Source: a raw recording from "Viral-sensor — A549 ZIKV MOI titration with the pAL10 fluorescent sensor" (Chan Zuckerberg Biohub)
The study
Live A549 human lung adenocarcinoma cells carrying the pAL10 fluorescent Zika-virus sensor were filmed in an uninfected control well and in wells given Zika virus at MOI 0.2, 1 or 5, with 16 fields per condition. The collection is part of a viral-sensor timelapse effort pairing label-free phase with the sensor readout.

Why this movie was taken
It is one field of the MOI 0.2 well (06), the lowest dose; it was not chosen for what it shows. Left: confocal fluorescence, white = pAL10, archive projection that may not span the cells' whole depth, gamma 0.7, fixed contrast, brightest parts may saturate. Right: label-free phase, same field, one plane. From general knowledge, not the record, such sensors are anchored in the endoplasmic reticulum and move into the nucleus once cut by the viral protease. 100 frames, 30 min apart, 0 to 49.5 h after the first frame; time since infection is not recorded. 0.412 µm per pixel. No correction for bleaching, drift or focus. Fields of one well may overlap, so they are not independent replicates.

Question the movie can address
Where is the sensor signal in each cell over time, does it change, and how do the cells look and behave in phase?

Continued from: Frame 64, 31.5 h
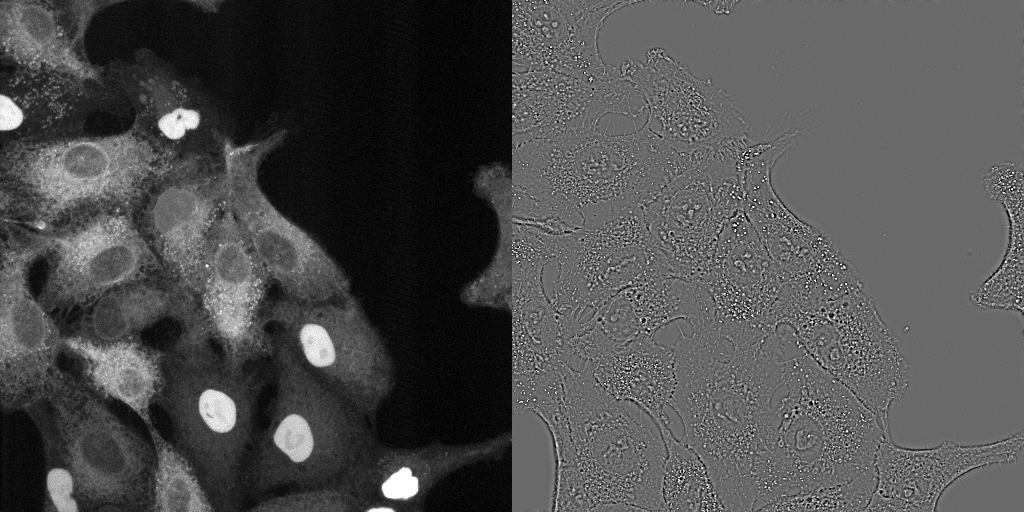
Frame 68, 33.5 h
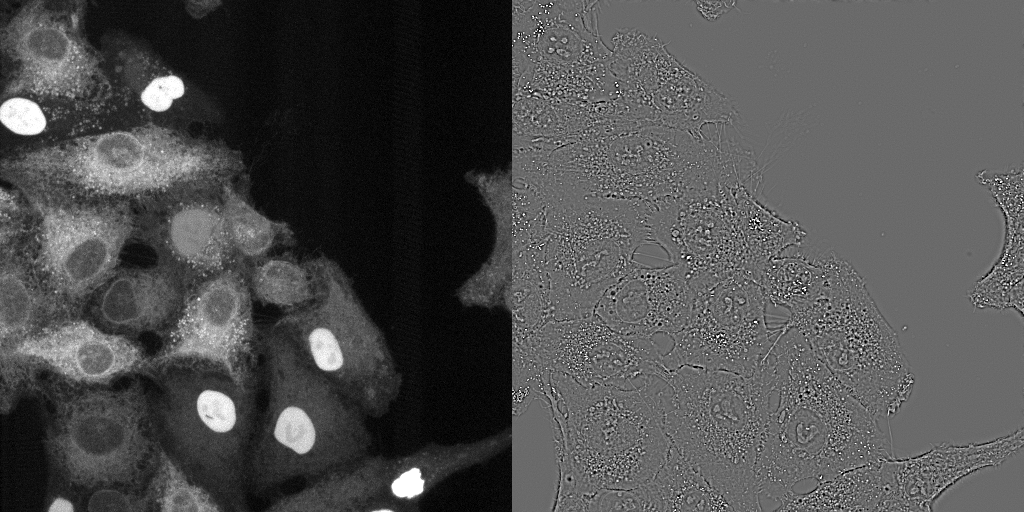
The candidate central cell is now switching, ending the long pause in new sensor cleavage. Its nuclear fill exceeds the surrounding cytoplasm by 32.5 h and the rim is lost, while the lacy ER pool thins to puncta by 33.0-33.5 h. The cell does not round, so cleaved sensor is probably being imported through an intact envelope, as in earlier switchers. Its nucleus is still far dimmer than theirs, so conversion is incomplete. Darker nuclei in adjoining cells again show no simple cell-by-cell front, although later spread from older infections remains possible.

The middle-right cell instead divides with its sensor uncut. It contracts onto retraction fibres at 33.0 h, with sensor clumped around a dark centre, then yields two small daughters by 33.5 h without bright nuclei, which supports a still-tethered pool. A different unswitched cell, above the central one, meanwhile extends its tip to the free edge, while the elongated cell keeps its rimmed nucleus and settles against the long-switched group.

The upper-middle switched nucleus closes around its dark notch but stays bilobed, which favours reversible indentation over breakup.

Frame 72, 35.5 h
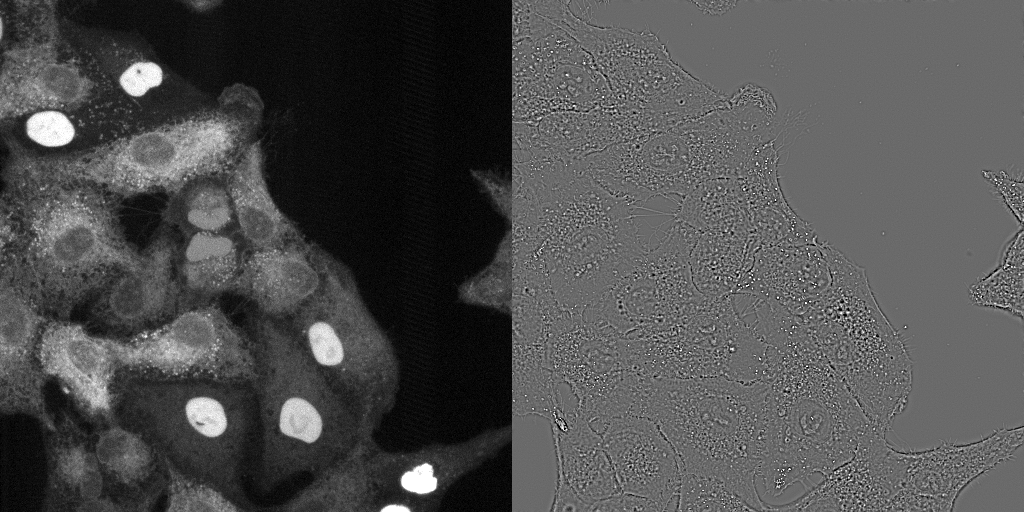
The partly switched central cell divides, and its daughters confirm that it holds a freed sensor pool. Its bright nuclear fill disperses through the cell by 34.0 h, consistent with envelope breakdown, so this sudden loss is not reversal of the switch. A dark, sensor-excluding patch at 34.5 h is probably the chromosomes; two daughters are apart by 35.0 h, and both concentrate sensor in flattened, facing nuclei by 35.5 h, probably by import through rebuilt envelopes. Sensor outside those nuclei suggests cleavage or import is still incomplete.

The middle-right daughters provide the contrast: they spread with nuclei darker than their granular cytoplasm, confirming a still largely tethered pool. The dim lower-left cell also contracts, and two small cells replace it by 35.0 h, probably daughters. Their nuclei are level with or slightly above their cytoplasm, making them new candidates for cleavage, not clear switches.

The upper-middle switched nucleus smooths further around its dark spot, again favouring reversible indentation.

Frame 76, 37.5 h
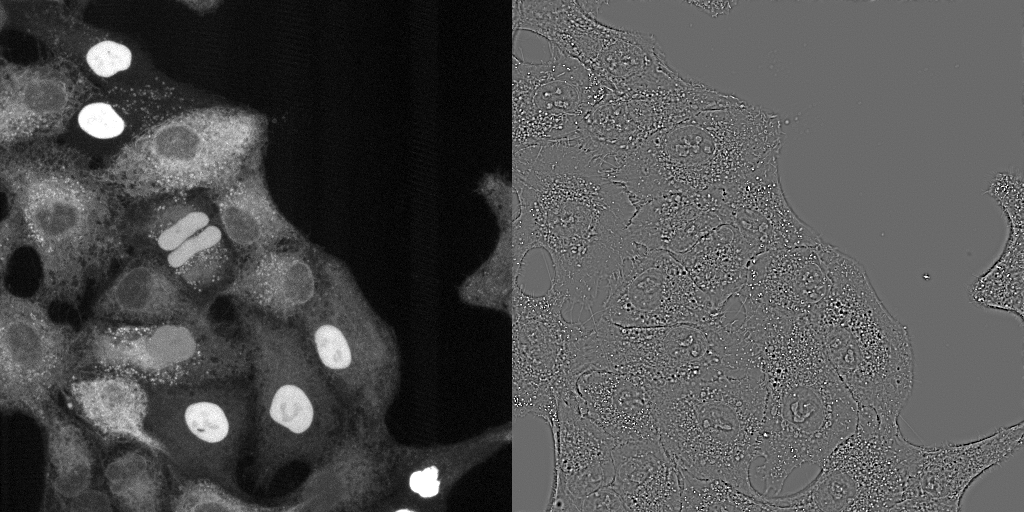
A further cell switches, and it does so without rounding up. It is the elongated cell that earlier drew back from the free edge and now borders the long-switched group. Its nucleus still has a faint rim at 36.0 h. By 36.5-37.5 h that nucleus is evenly filled and the rim is lost, which fits cleaved sensor being imported through an intact envelope. Granular sensor remains in its cytoplasm, so conversion is partial. The neighbour beside it, one of the sisters born near 29 h, still keeps most sensor outside the nucleus, so adjoining cells again convert independently.

The central switched daughters confine sensor more sharply to their nuclei while their cytoplasm dims, supporting continued import after mitosis. Their nuclei become smooth, parallel rods that turn together and stay pressed along the division plane. They have not rounded or separated in two hours, so cells probably remain crowded or linked; incomplete cytokinesis is possible.

The lower-left daughters now show rimmed nuclei no brighter than their cytoplasm, weakening their candidacy. The upper switched cells remain motile, their nuclei drawing closer together.

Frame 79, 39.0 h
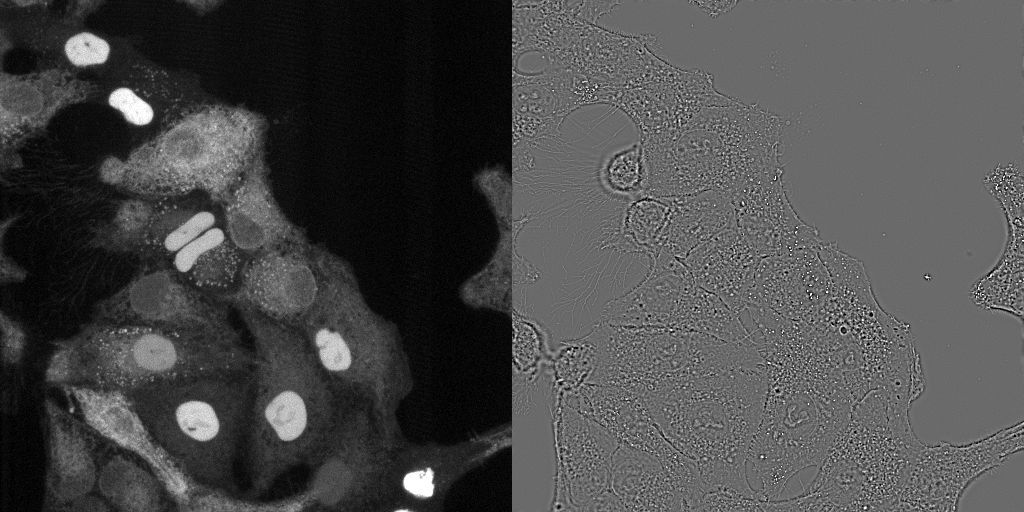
Two neighbouring unswitched cells on the left divide almost together, each with its sensor apparently still tethered. The upper one is spread at 38.0 h, then by 38.5 h has pulled onto retraction fibres with sensor in bright clumps around a dark centre, probably ER excluded from the spindle and chromosomes. By 39.0 h two small, rounded daughters stand apart at the edge of the gap it left. The left-edge cell contracts similarly and gives way to two rounded bodies joined by a narrow link, probably daughters. None has a bright nucleus, although nuclei are too indistinct to exclude slight cleavage. Fine sensor-bearing fibres still mark the vacated area.

As that gap opens, the switched nucleus beside it narrows to a dumbbell, perhaps squeezed as its cell changes shape. One long-switched nucleus on the right also becomes notched beside a vesicle-rich region. Both cells remain attached.

The recently switched elongated cell keeps its nuclear sensor while its cytoplasmic granules thin, supporting continuing conversion. The central daughters' rod-like nuclei stay paired. A new conversion also begins, again without rounding: in the dim cell beside the lower-right switched daughters, the nucleus draws level with its cytoplasm near 38.0 h and rises modestly above it by 38.5-39.0 h.

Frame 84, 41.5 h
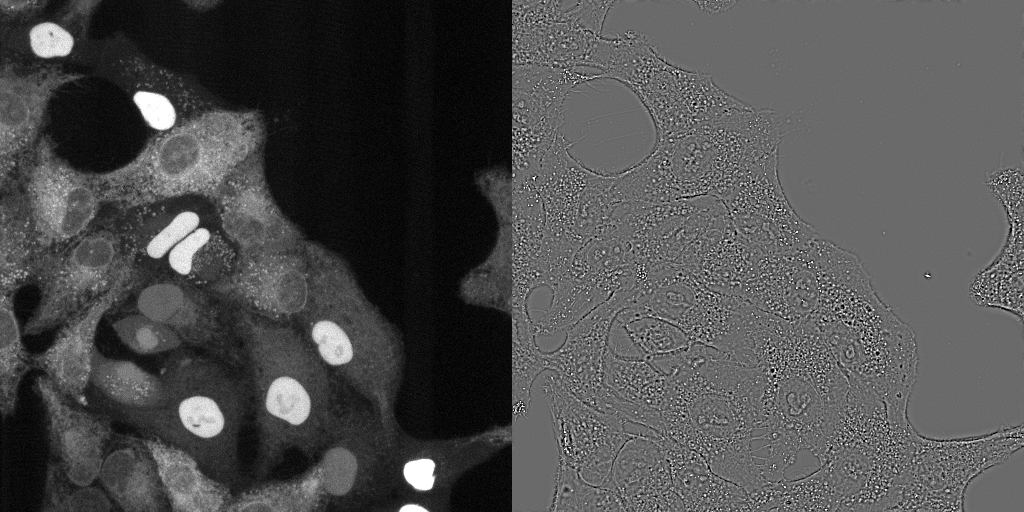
The partly switched elongated cell divides, showing that its nuclear sensor is a freed pool. By 40.5 h the nuclear fill has dispersed through the contracting cell around a dark patch, probably chromosomes, as expected when the nuclear envelope breaks down. The cell is compact at 41.0 h, and two daughters lie apart by 41.5 h. The upper one already concentrates sensor in a small nucleus, while the lower one's fill is diffuse, so re-import is probably just beginning.

The dim cell just above this pair starts converting without rounding: its nucleus draws level with the cytoplasm near 39.5 h, rises above it from 40.0 h and is clearly brighter by 41.0 h. The dim cell near the lower-right switched daughters, already filling at 39.0 h, brightens further while its cytoplasm stays dim, which confirms its switch.

The two upper left-hand daughters spread into the gap with rimmed nuclei no brighter than their granular cytoplasm, confirming a still-tethered pool. The remaining opening rounds up with a smooth edge, suggesting tension along the bordering cells. Beside it, the dumbbell-shaped switched nucleus loses its waist, so that squeezing was reversible.

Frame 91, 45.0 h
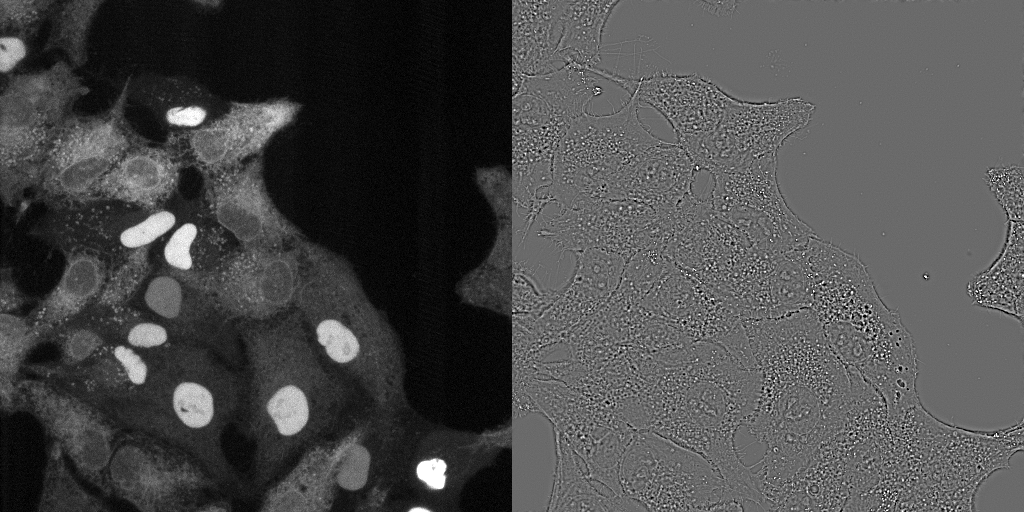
The unswitched cell between the round gap and the free edge divides with its sensor still tethered. At 42.5 h it contracts, with sensor clumped around a dark centre, and by 43.0 h it is two small daughters. By 44.0 h both respread with rimmed nuclei darker than their cytoplasm. Its contraction removes part of the gap's border, and the daughters and a process from the left-hand cell then partly fill the space.

The newly divided elongated cell's daughters confirm inheritance of freed sensor: both refill their nuclei by 42.0-42.5 h, then their cytoplasm dims to puncta. The two dim cells that began converting earlier stay switched, their even nuclei standing out more as cytoplasm dims. Their modest brightness may reflect a small sensor stock.

The switched nucleus beside the gap, the one pinched into a dumbbell near 39 h, folds sharply as its dividing neighbour pulls away. It appears as a thin bright crescent at 44.0 h, then recovers as a grooved oval, again favouring mechanical deformation, though tilt out of focus may contribute. The former upper-middle nucleus, which had folded so often, has travelled to the upper-left edge and stays smooth. The central rod-shaped nuclei finally move apart, weakening the case for failed cytokinesis.

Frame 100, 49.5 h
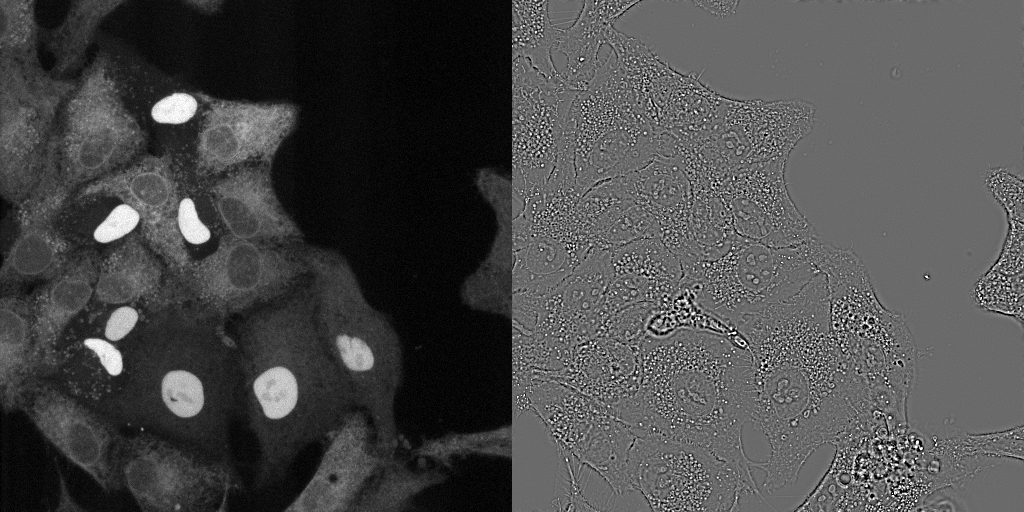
Switched cells now die, the first clear deaths here. The dim switched cell in the middle, which began converting near 40 h, keeps an even nuclear fill at 46.0 h, although in phase it has already contracted into a knobbly mass. By 46.5 h its sensor is gone, leaving faint vesicle-like rings. Losing a freely diffusing protein within half an hour suggests plasma-membrane rupture, whereas in mitosis the signal dispersed but stayed inside the cell. Neighbours then close in as its remains shrink to a refractile strand.

The dim switched cell at lower right and the brighter switched daughter beside it both still hold nuclear sensor at 48.5 h, and both have lost it by 49.0 h, when bubbling masses replace them in phase. At 48.5 h the daughter's cytoplasm also brightens while its nucleus is still filled, as if the nuclear envelope had begun to leak. Both probably died, though the daughter lies at the field edge and is less certain.

Death thus follows the switch by about six to seven hours in the middle cell and about ten in the lower-right one, while the original switched cells at lower centre, and others, stay spread with intact nuclei. One long-switched nucleus on the right becomes smaller, grooved and slightly dimmer, possibly under stress. Viral killing is plausible, and blebbing cells are common in a field infected at MOI 5, but the cause is not shown here.

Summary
PAL10 probably reports Zika protease by changing compartment: uncut sensor stays on the ER and nuclear envelope, and the cleaved part enters the nucleus. At 0 h two neighbouring cells had already switched, and one divided at 7-7.5 h. New conversions began at the lower right (13.5-16 h), then in four more cells (16.5-19 h). Later ones came singly: a central cell (31-33.5 h), an elongated cell (36.5-37.5 h), a dim cell at lower right (from about 38.5 h) and a dim middle cell (from about 40 h). Nuclei filled over roughly one to two hours without rounding, while the ER signal thinned, often to puncta.

Unswitched cells kept dividing with sensor clumped outside the chromosomes. Freed sensor instead flooded mitotic cells and refilled daughter nuclei. Switching followed no simple front. The 13.5-19 h group coincides with the start of switching in a field infected at MOI 5 (about 11.5-16.5 h), so it is probably first-round infection; those after 31 h could be spread. The first deaths appeared late: the dim middle cell lost its signal by 46.5 h, and probably two more cells died by 49 h. Many cells remained unswitched.

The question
The movie answers the question partly. Sensor location and its change are clear: it is on the ER with rimmed, dark nuclei in most cells at 0 h, filling a nucleus at the lower right by 16.0 h, and concentrated in eight nuclei by 49.5 h. In phase, switched cells mostly stay spread, crawl and divide. Mitotic rounding at 25.5-27.0 h and the new daughters at 35.5 h show this. Contraction into a knobbly mass around 46.0 h and bubbling debris at 48.5-49.5 h show late damage. Two uninfected fields, sampled across the 49.5 h, showed no nuclei filled like these, while a field at MOI 5 switched widely, which supports virus as the usual cause. The movie cannot prove that virus caused each switch or death, or date infection. That needs more control and high-dose fields and a direct viral marker.

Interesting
1. The first switched cells may differ from later ones. Their nuclei are full at 0 h, yet no nucleus was filled through 10 h in the MOI 5 field. Their lineage has smooth, dim cytoplasm without obvious puncta, and all three visible members survive to 49.5 h, whereas two dim late switchers died about seven and ten hours after converting. Virus-independent freed sensor is therefore a serious alternative to a tolerated infection. Confidence in the difference is moderate, in its cause low. Test by counting bright nuclei in many uninfected fields, staining for NS3 and double-stranded RNA, and adding a protease inhibitor.

2. Switched cells complete mitosis, in at least four divisions (7-7.5, 26-27, 34-35 and 40-41.5 h). Infection, if present, can therefore be inherited and add positive cells without spread. The divisions are certain, inherited infection is not. Test with lineage tracking, viral RNA staining of daughters and neutralising antibody to block new entry.

3. Later-switched nuclei fold, notch and recover, for example one at 20-25.5 h and another at 39-44.5 h. Crowding or viral remodelling of ER and cytoskeleton could deform them; confidence in reversibility is fairly high, in cause low. Test with lamin and microtubule imaging against uninfected cells.

